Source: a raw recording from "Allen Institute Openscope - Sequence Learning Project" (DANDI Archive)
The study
Head-fixed mice on a running wheel passively watch three 2 s natural movie clips (A, B, C) while multi-plane two-photon imaging records four visual cortical areas at two depths each. Random-order sessions precede and follow training sessions with a fixed A-B-C order. It asks whether cortical neurons come to predict a learned sequence, and whether this is common to several areas.

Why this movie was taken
It is one excerpt of many recordings, not chosen for its content, so it may be uneventful. Awake male mouse 703100 (139 days; Cux2-CreERT2;Camk2a-tTA;Ai93), 47 min into a training session, repeats 469-479 of 500, after two earlier training sessions. Anteromedial visual cortex (AM), 154 µm deep. GCaMP6f in upper-layer excitatory neurons brightens when a cell fires. Left: fluorescence. Right: dF/F against each pixel's median in this clip, 0% black to +77% white; steady brightness is therefore not shown there, and flickering speckle is noise. Clips run back to back: C from 0.8 s, A from 2.8 s, B from 4.8 s, each recurring every 6 s. Running speed, in 3 s means, is 22-41 cm/s. 142 frames over 59.25 s, about 0.42 s apart, each averaging 4 raw frames; pixels 1.21 µm. Motion-corrected by the authors, smoothed, fixed contrast; no bleaching correction.

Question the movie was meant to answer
Which structures, if any, change in brightness during the repeated sequence, when, and is there any relation to clip onsets or running?

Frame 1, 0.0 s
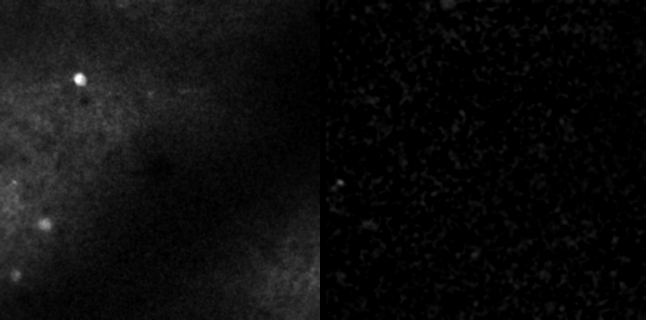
The filmed tissue is upper-layer cortex in AM, a higher visual area, where Cux2-lineage excitatory neurons carry GCaMP6f. When such a cell fires, calcium enters through voltage-gated channels and the sensor brightens within tens to hundreds of milliseconds, then fades over several hundred more, so each frame reports recent spiking rather than single spikes. In other mouse work, these neurons combine visual input with recurrent, feedback and running-related signals; in AM, running is on average linked to lower activity during visual stimulation, with cells tuned both ways [PMC8967903]. The experiment asks whether repeating A-B-C leads them to respond to, or anticipate, particular clips.

At this moment clip B is past its midpoint and the population is mostly quiet. Three compact bodies, probably somata, stand out from a diffuse haze of dendrites, axons and out-of-focus cells. The brightest is nearly absent from dF/F, so it is close to its usual level; high resting calcium or heavy sensor expression could keep it bright without current firing. Its centre is at the display ceiling, so whether the nucleus is filled cannot be judged. Only a tiny spot at the left edge, perhaps a process or part of a cell, is clearly above its median, with a fainter rise in the middle soma and at the upper border. The broad dark band is probably the shadow of an overlying surface vessel, so silence there cannot be read as inactivity.

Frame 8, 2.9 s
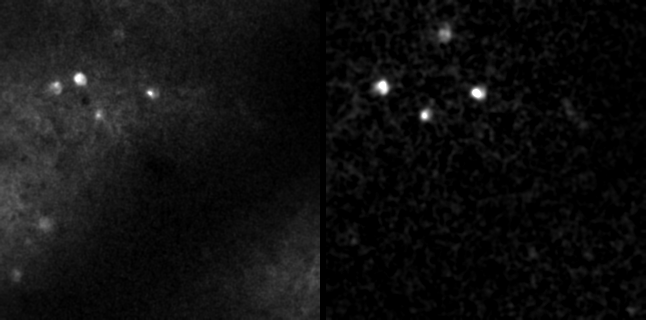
A small group of neurons fires together around the switch from clip C to clip A. Through most of C the population stays quiet; then one small body below the steadily bright soma begins to brighten at 2.5 s. By 2.9 s it is stronger, two nearby bodies are strongly bright, and a fourth, nearer the upper border, is weaker. Such a steep rise within one frame fits bursts of spikes loading GCaMP6f with calcium. The three later cells could be driven by A's onset at 2.8 s, arriving through visual input to AM. The early riser seems to start before it, which could reflect late C content, spontaneous firing or anticipation; one repeat, with 0.4 s averaging, cannot separate these.

The tiny left-edge spot seen earlier was brief and is gone by 0.4 s. A larger left-edge soma below it and another small spot beside it are active then, 1.6 s into B, and have largely faded by 0.8 s. The brightest soma's dF/F did not change, which supports the idea that its brightness is not current firing.

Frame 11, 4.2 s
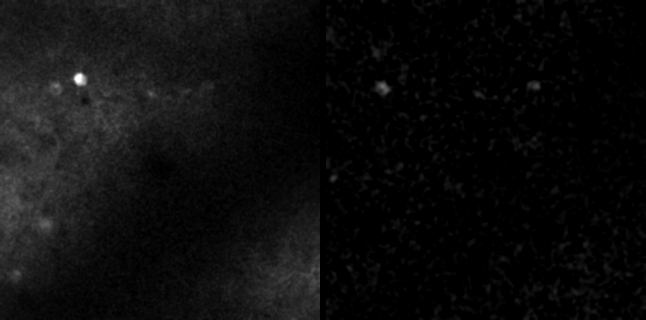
The neurons that fired at the switch to clip A do not fade together; activity shifts among a few cells during A's first second, then mostly dies away while the clip is still playing. The cell flanking the steadily bright soma on the side away from the row and the small early riser below it both fall sharply by 3.4 s, then brighten again, less strongly, at 3.8 s. This suggests two separate bursts; a brief axial shift of the tissue in this running mouse could have dimmed them, but the row cell keeps its signal in the same frame. That bright cell farther along the row stays strong through 3.4 s and fades by 3.8 s, while a new neighbour beyond it joins at 3.4 s and holds until 3.8 s.

By 4.2 s only weak signal remains in two cells, as expected once spiking stops and calcium is cleared. Different cells may follow different moments of A, rather than its onset alone, but later repeats must show whether this order recurs.

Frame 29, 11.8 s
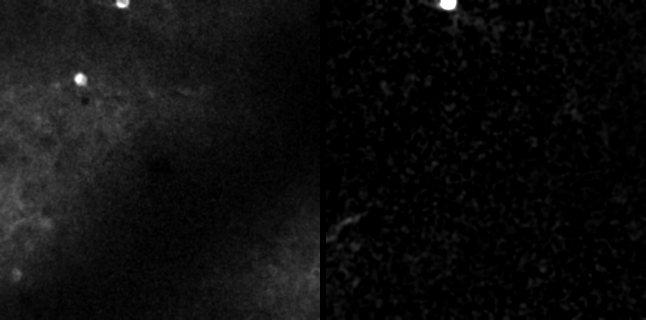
Part of the clip-A group fires again on the next repeat, and another cell marks the switch from A to B. The row cell is already rising at 8.8 s, as A begins, and peaks at 9.2 s. By 9.7 s the cell beyond the row is strong, and so is a cell beside the steadily bright soma on the side facing the row, which was barely active in the first A. The row cell and the cell beyond it are repeats, so a stimulus-locked response becomes more likely; the first A's flanking cell stays silent in this A and fires weakly in early B instead.

An upper soma is active from 4.6 to 5.5 s and, more strongly, from 10.5 to 11.3 s. Both rises begin late in A and peak just after B starts, so late-A drive or anticipation could cause them.

Clip B may have its own recurring cells. The left-edge soma active at 0.4 s brightens again at 6.3-6.7 s, late in B. A soma cut by the upper border flares from 11.3 s, 0.5 s into B, where weaker signal appeared at 0.0 and 5.5 s; the larger flare suggests more spikes. The thin left-edge process at 11.8 s is probably an active neurite, unless a focal shift exposed it. Running stays too continuous to separate its contribution.

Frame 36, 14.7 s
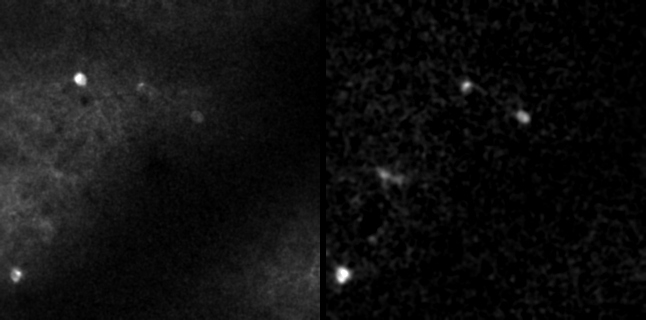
Clip C now recruits its own succession of cells, as the late-B activity dies away. The upper-border soma stays strong to 12.2 s and then decays over about 0.8 s, as expected once spiking stops and calcium is cleared, while the left-edge process peaks at 12.2 s and is gone by 12.6 s.

A soma at the right edge rises at 13.0 s, 0.2 s into C, peaks at 13.4 s and has nearly cleared by 13.9 s. Three others are then active: one shows a ring, consistent with GCaMP6f filling the cytoplasm but not the nucleus, and fades quickly, whereas the outer row cell stays active through 14.7 s. Because this row cell starts about 0.9 s before A, its firing here cannot be a response to A's onset.

At 14.7 s a lower-left soma fires strongly and another row cell joins. Late C content, anticipation or spontaneous firing remain possible, and frame averaging may include A's first moments. The elongated signal near the left is probably a process, though a slight focal shift could contribute.

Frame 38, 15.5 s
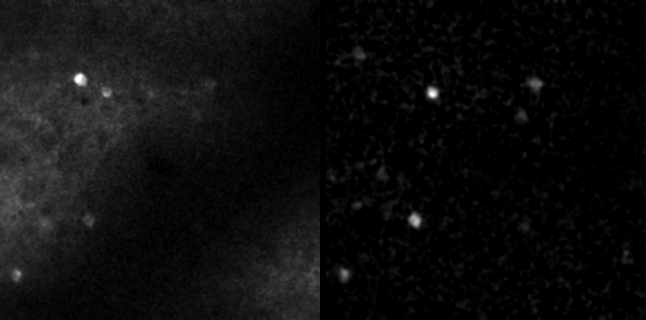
Activity passes between neighbouring cells during clip A's first 0.7 s rather than rising everywhere together. The two cells that were active just before A, one in the row and the outer row cell, have weakened by 15.1 s. The row cell immediately beside the former, which also fired in the two previous showings of A, flashes strongly at 15.1 s, about 0.3 s into A, but is almost gone by 15.5 s. That suggests a brief burst.

The cell beside the steadily bright soma, on the side facing the row, is faint at 15.1 s and strong at 15.5 s, 0.7 s into A. It is the cell that peaked 0.9 s into the previous A, so its timing is similar on both occasions and a response to A's early content becomes more likely. The cell beyond the row strengthens at 15.5 s too, for a third A. A soma lower in the field fires at 15.5 s after an earlier transient at 13.9 s in C, so it is not tied to A alone.

The lower-left soma stays bright through 15.1 s and then declines. Because it was already active at 14.7 s, A's onset alone does not easily explain it.

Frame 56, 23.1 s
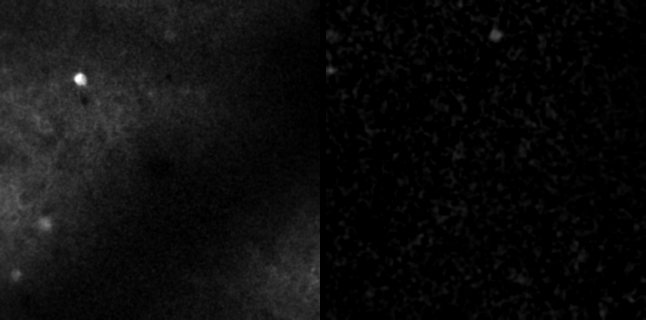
Two lower-left neurons give the largest calcium signals so far, and their bursts start at different times. The lower-left soma, nearly quiet as A ends, rises at 17.2 s, 0.4 s into B, peaks near 17.6 s and stays high to 18.5 s, then declines across C until only a trace remains at 21.9 s. That is slow for GCaMP6f, suggesting a heavy calcium load or continued spiking. Its peak around A's onset last cycle argues against a fixed clip preference.

Its neighbour's branches light up at 18.9 s, just after C begins, with a step in its soma; a second, larger burst starts at 20.2 s, still 0.6 s before A, and peaks at about 21.0 s with its branches already dark. Backpropagating spikes or local dendritic calcium entry could light the branches. It remains raised at 23.1 s, hidden in dF/F by a high median.

Three cells active in A at 15.5 s fire again at 21.4-21.9 s: the one beside the steadily bright soma, the lower soma and the cell beyond the row, strengthening the case for responses to A's content; the row cell barely responds this time. By 23.1 s they are quiet and the upper soma is active around an A-to-B switch for a fourth time.

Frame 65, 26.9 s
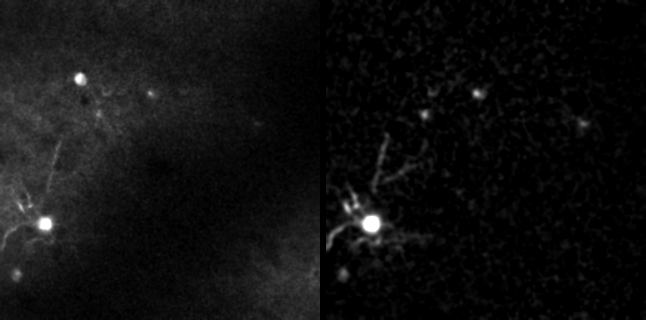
The dendrite-bearing lower-left neuron fires heavily again at the switch from C to A, one cycle after its similar event at 20.2-21.0 s. It first gives a smaller transient with branches from 24.8 s, as C starts, peaking at 25.2 s and declining through 26.1 s. It is rising again at 26.5 s, about 0.3 s before A, and by 26.9 s its soma and branches are strongly bright, as expected if a burst of spikes spreads back into the dendrites. Branches that look detached probably dip out of the imaging plane. Recurrence makes timing to the sequence more plausible. The rise before A points to late-C drive or anticipation rather than A's content, though two events cannot separate these.

The other lower-left soma peaks at 25.6 s, during C, after earlier peaks near A's onset and in B, which further weakens any fixed preference. The left-edge soma shows a ring at 23.5 s, is strongest at 24.4 s, late in B as before, and fades by 25.2 s. The early riser also begins at 26.5 s, before A, and at 26.9 s it is joined by the row cell and a cell farther to the right.

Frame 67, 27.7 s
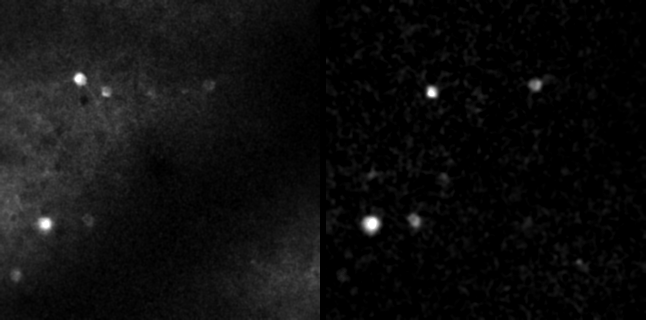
Clip A again recruits three cells that were active during its previous two showings. The cell beside the steadily bright soma is faint at 26.9 s and strong by 27.3 s, 0.5 s into A; this is its fourth consecutive A. The cell beyond the row rises more gradually, for a fifth, and the same lower soma joins at 27.7 s with a cytoplasmic ring. All three rise mainly after A's onset, which fits a drive from A's early content better than anticipation of the switch. Fixed order still leaves clip content and position in the sequence inseparable. The early riser is gone by 27.3 s and the row cell by 27.7 s, so activity is handed on again.

The lower-left neuron's dendrites go dark within one frame, by 27.3 s, while its soma stays bright. Thin branches probably clear calcium faster because they have more membrane per volume; a small focal shift could contribute.

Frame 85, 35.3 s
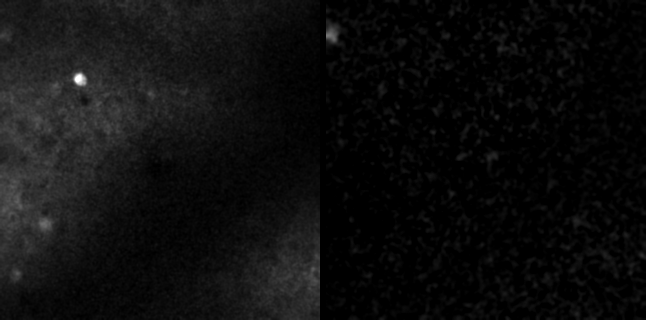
The population again moves from one group of cells at the switch to clip A to another during A, with sparse firing between. Most of A's cells are quiet by 29.0 s, and the lower-left neuron's signal has fallen close to its median by 30.3 s, still above the resting level it reached early on. The left-edge soma is active then, late in B as in every B so far, which supports a recurring B response.

At 32.8 s the early riser below the steadily bright soma fires strongly, as it did near earlier C-to-A switches, together with a cell next to the row cell. Visual delay and sensor rise leave little time for A itself to drive this, so late-C drive or anticipation is plausible, though frame averaging blurs the onset. The lower-left neuron also rises, much less than at the two previous switches.

The row cell takes over at 33.2 s, and by 33.6 s the cell beside the steady soma and the one beyond the row are strongly active, the former in A for a fifth consecutive cycle and the latter for a sixth. All three are fading by 34.0 s. At 35.3 s, in B, an upper-left edge soma stands out; it was already active in A, so B's onset did not start it. The upper soma is weakly active around both A-to-B switches, at 29.0 and 34.9 s.

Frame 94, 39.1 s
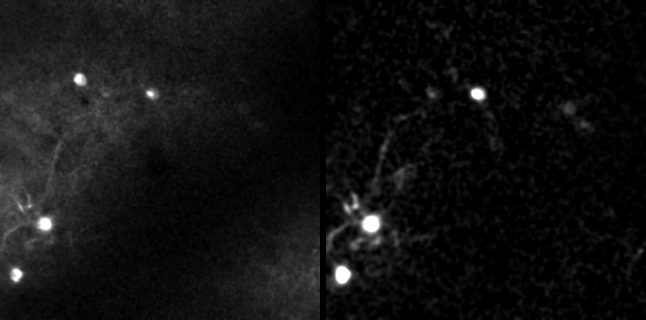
The lower-left dendrite-bearing neuron fires around the C-to-A switch for a fourth consecutive cycle, after an earlier burst at C's onset. At 37.0 s, 0.2 s into C, its soma and branches brighten together, much as spikes invading the dendrites would produce; by 37.8 s the branches are dark and the soma is fading. It is rising again at 38.7 s, just before A, and is intensely active with wider branches at 39.1 s. This resembles the pair of events at 24.8-25.2 and 26.5-26.9 s, so two preferred moments are possible, with late-C drive or anticipation behind the second.

A small soma between the two lower-left neurons, last clearly active at 4.6 s, flares at 38.2 s, 1.4 s into C, and declines through 39.1 s. The lower neighbour fires at 38.7 s, just before A, but its variable history argues against tight locking. The early riser appears at 38.7 s and is nearly gone by 39.1 s, when the row cell is strongly active and the cell beside the steady soma only faintly so, as in other early-A frames.

The left-edge soma is active again late in B, peaking at 36.6 s, which extends its recurrence.

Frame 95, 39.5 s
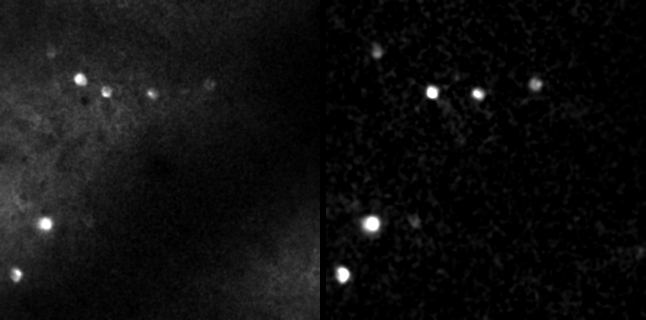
Clip A again hands activity from the cells firing at the switch to those driven by its early content. The cell beside the steadily bright soma, only faint at 39.1 s, is strongly active at 39.5 s, 0.7 s into A, for a sixth consecutive cycle, and the cell beyond the row has appeared, for a seventh. The row cell between them is already weakening. A faint soma to the right of the dendrite-bearing neuron is probably the lower cell seen in earlier showings of A. Rises that follow A's onset favour a visual drive over anticipation for this group. An upper-left cell also comes on; it was active at a similar moment in most earlier As, more weakly, so it probably belongs to the same group.

The lower-left neuron's branches go dark in one frame while its soma stays saturated, repeating what happened at 27.3 s. Faster calcium clearance in thin branches remains the likely reason, although a slight focal shift could contribute. Its lower neighbour also stays bright, through residual calcium or continued spiking.

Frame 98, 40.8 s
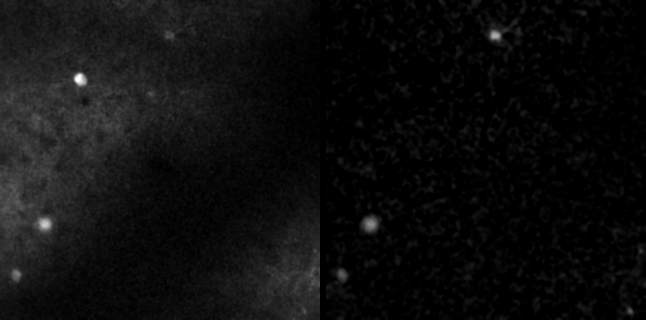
Clip A's response dies away and a different neuron fires at about the switch to B. The cell beside the steadily bright soma, its row neighbour and the cell beyond the row all weaken at 39.9 s; only traces remain at 40.3 s and none at 40.8 s. This fits spiking that ended well before A did, followed by calcium clearance, so these cells probably follow A's early content rather than the whole clip.

The two lower-left neurons fade more slowly and remain above their medians at 40.8 s, probably because their larger bursts left more calcium to clear, though some continued spiking is possible.

An upper soma, silent at 40.3 s, is active at 40.8 s with a thin process, probably a dendrite, in which calcium has also risen. It is the soma active, strongly or weakly, around every earlier A-to-B switch. Frame averaging hides whether this rise preceded B, but its rises at 4.6 and 10.5 s began before B, so late-A drive or anticipation is likelier than B's first moments.

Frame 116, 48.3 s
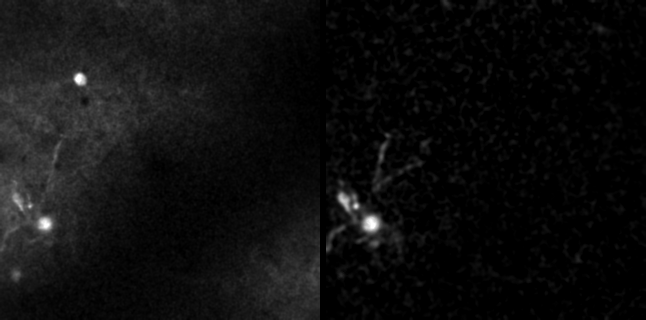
The lower-left dendrite-bearing neuron gives no large burst at this C-to-A switch. It fires strongly at 42.9 s, as C begins, with its branches, and is declining by 44.1 s; its decay only pauses between 44.5 and 45.0 s, around A's onset, a sign of at most a small added calcium entry. By 45.8 s it is almost dark in dF/F, though still above its early resting level. At 48.3 s its soma and branches light up together, about 0.5 s before C, so neither of its proposed preferred moments is strict. Its lower neighbour jumps at 44.5 s, peaks at 45.0 s and is declining by 45.8 s, so the two are not tightly coupled.

Other cells are more consistent. The early riser fires before A at 44.5 s, and by 45.4 s the cell beside the steady soma and the cell beyond the row are active, in A for a seventh and an eighth cycle. The upper soma rises at 46.6 s and peaks at 47.1 s, again at the A-to-B switch.

The left-edge soma is active at 42.4 s and again at 48.3 s, late in B. Its shape at 48.3 s merges with the bursting neuron's branches, but it has fired at this place late in each B without them, so it is probably a separate cell.

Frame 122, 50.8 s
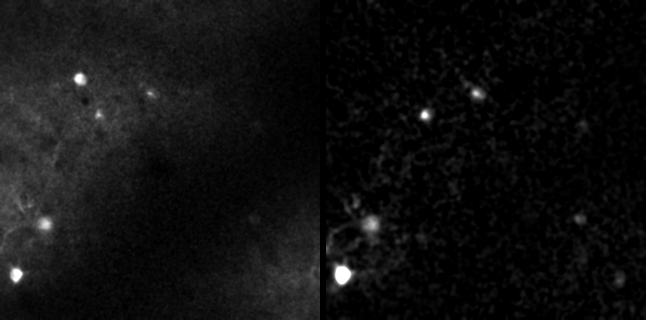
The population is nearly silent through most of C, then several cells fire together at the switch to A. The early riser is barely detectable at 50.4 s and strong at 50.8 s, alongside a row cell. A has only just begun, so late-C drive or anticipation again seems more likely than A's own content, though frame averaging blurs the onset.

The dendrite-bearing lower-left neuron clears much of its calcium over about 2 s, then brightens again at 50.8 s with faint branches, once more at the switch. Its lower neighbour goes from quiet to saturated within one frame, suggesting an intense burst. That neighbour has now been active around three consecutive switches, so its timing may be less loose than earlier notes implied. The surrounding cells show no common dimming or brightening that would suggest a focal shift.

The left-edge oval outlasts the thin branches at 48.7 s and does not refill when nearby branches brighten at 50.8 s, as expected of a separate soma.

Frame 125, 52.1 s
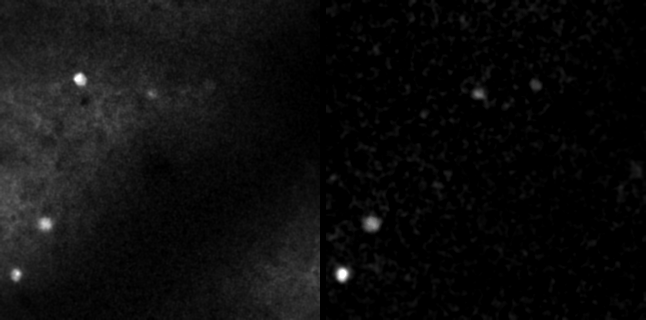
Clip A again hands activity from the cells firing at the switch to a later group, but with one regular member nearly missing. The early riser is almost dark by 51.3 s, while the row cell peaks then, 0.5 s into A, and fades by 52.1 s. The cell beyond the row rises more gradually to a peak near 51.7 s, continuing its recurrence in every A, and the upper-left cell joins it. The cell beside the steadily bright soma shows only a slight rise at 51.7 s, so its drive by A's early content is not fully reliable.

The dendrite-bearing neuron's soma goes on to saturate at 51.3 s, so it burst at this switch after all. Its branches dim while the soma brightens, as expected if thin dendrites load and clear calcium faster, though a slight focal shift could contribute. Both lower-left neurons then decline slowly, the lower neighbour holding more signal, probably from a larger calcium load or continued spiking.

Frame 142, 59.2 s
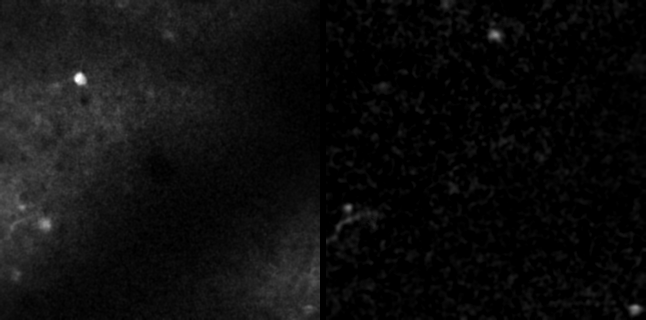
The last cycle repeats the main sequence: an A-to-B cell at 52.9 s, a late-B cell, near silence in C, a group at the C-to-A switch, then A's own group. The left-edge soma peaks at 54.6 s without the dendrite-bearing neuron's branches, as it has late in every B. At 56.7 s, about 0.1 s before A, that neuron lights up with its branches, alongside the early riser and a right-hand cell that was already rising at 56.3 s. This favours late-C drive or anticipation over A's content, within the limits of frame averaging. The lower neighbour stays quiet at 56.7 and 58.0 s, ending its run of three switches.

The row cell peaks at 57.1 s, and by 57.6 s the cell beside the steady soma is strong again, with the upper-left cell and the cell beyond the row, so its earlier miss was trial variability.

The upper soma peaks at 58.8 s, at the switch to B, for the tenth time, and is fading at 59.2 s. A branch near the dendrite-bearing neuron then brightens with little change in that soma. It follows the path of the process lit at 11.8-12.2 s rather than the branches that light with the soma, so it is probably another neuron's process. Continuous running leaves its influence unresolved.

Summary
Upper-layer excitatory neurons in AM fire in sparse, brief bursts. GCaMP6f brightens as calcium enters and dims as it is cleared, over a few hundred milliseconds after small bursts and about 2 s or more after large ones.

Small groups fired in a repeated order. Near the C-to-A switch came the early riser (2.5, 20.6, 26.5, 32.8, 38.7, 44.5, 50.4–50.8, 56.7 s), then the row cell, in every A but weakly at 21.0 s. The cell beyond the row followed in all ten As. The cell beside the steadily bright soma, on the side facing the row, fired in eight, from 9.7 to 57.6 s, and barely in the first A and at 51.7 s. An upper soma marked all ten A-to-B switches, weakly at some, and a left-edge soma fired in the later part of all ten Bs.

The dendrite-bearing neuron was less regular: from 18.9 s it burst near C's onset in some cycles and near the C-to-A switch in most. Its lower neighbour had no fixed phase.

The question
Mostly yes. Individual somata and some dendrites change, without a general rise at clip onsets. Sixteen of 25 measured spots were locked to the 6 s cycle; none of 37 were in the same mouse's random-order session six days earlier. A's group peaked 0.3–1.0 s after onset, which fits visual drive. The early riser began before A at 26.5 and 50.4 s, so A cannot have started those events.

Other sessions of this field help, if cells are matched correctly by position. Several kept their phase from the first training session, four days earlier. In the random-order session the upper-left cell answered all five As whatever preceded them, and the early riser fired near most C endings, also when B or C followed, although sometimes early in C. That favours late-C drive over learned anticipation.

Field activity did not follow running. The dendrite-bearing neuron's bursts began as running rose from about 26 to 36 cm/s, but one such change shows no cause.

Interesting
1. The brightest soma stayed steady throughout, its dF/F within about 4%. A soma at the matching place fired large bursts with lit dendrites in the random-order session, so it is probably a working neuron, brightly labelled and silent here. I am fairly sure. Z-stacks and tracking across days could confirm it.

2. The dendrite-bearing neuron's branches lit with its soma at 26.9 and 39.1 s, then darkened within one frame while the soma stayed bright. Backpropagating spikes followed by faster clearance in thin branches would explain this. I am moderately sure; a focal shift could contribute. Faster volumetric imaging with a structural marker would test it.

3. A branch near that neuron lit at 11.8–12.2 s and again at 59.2 s, both in B, on a path different from the branches that light with the soma. It is probably another cell's process responding in B. My confidence is moderate. Tracing it in a z-stack would settle whose it is.

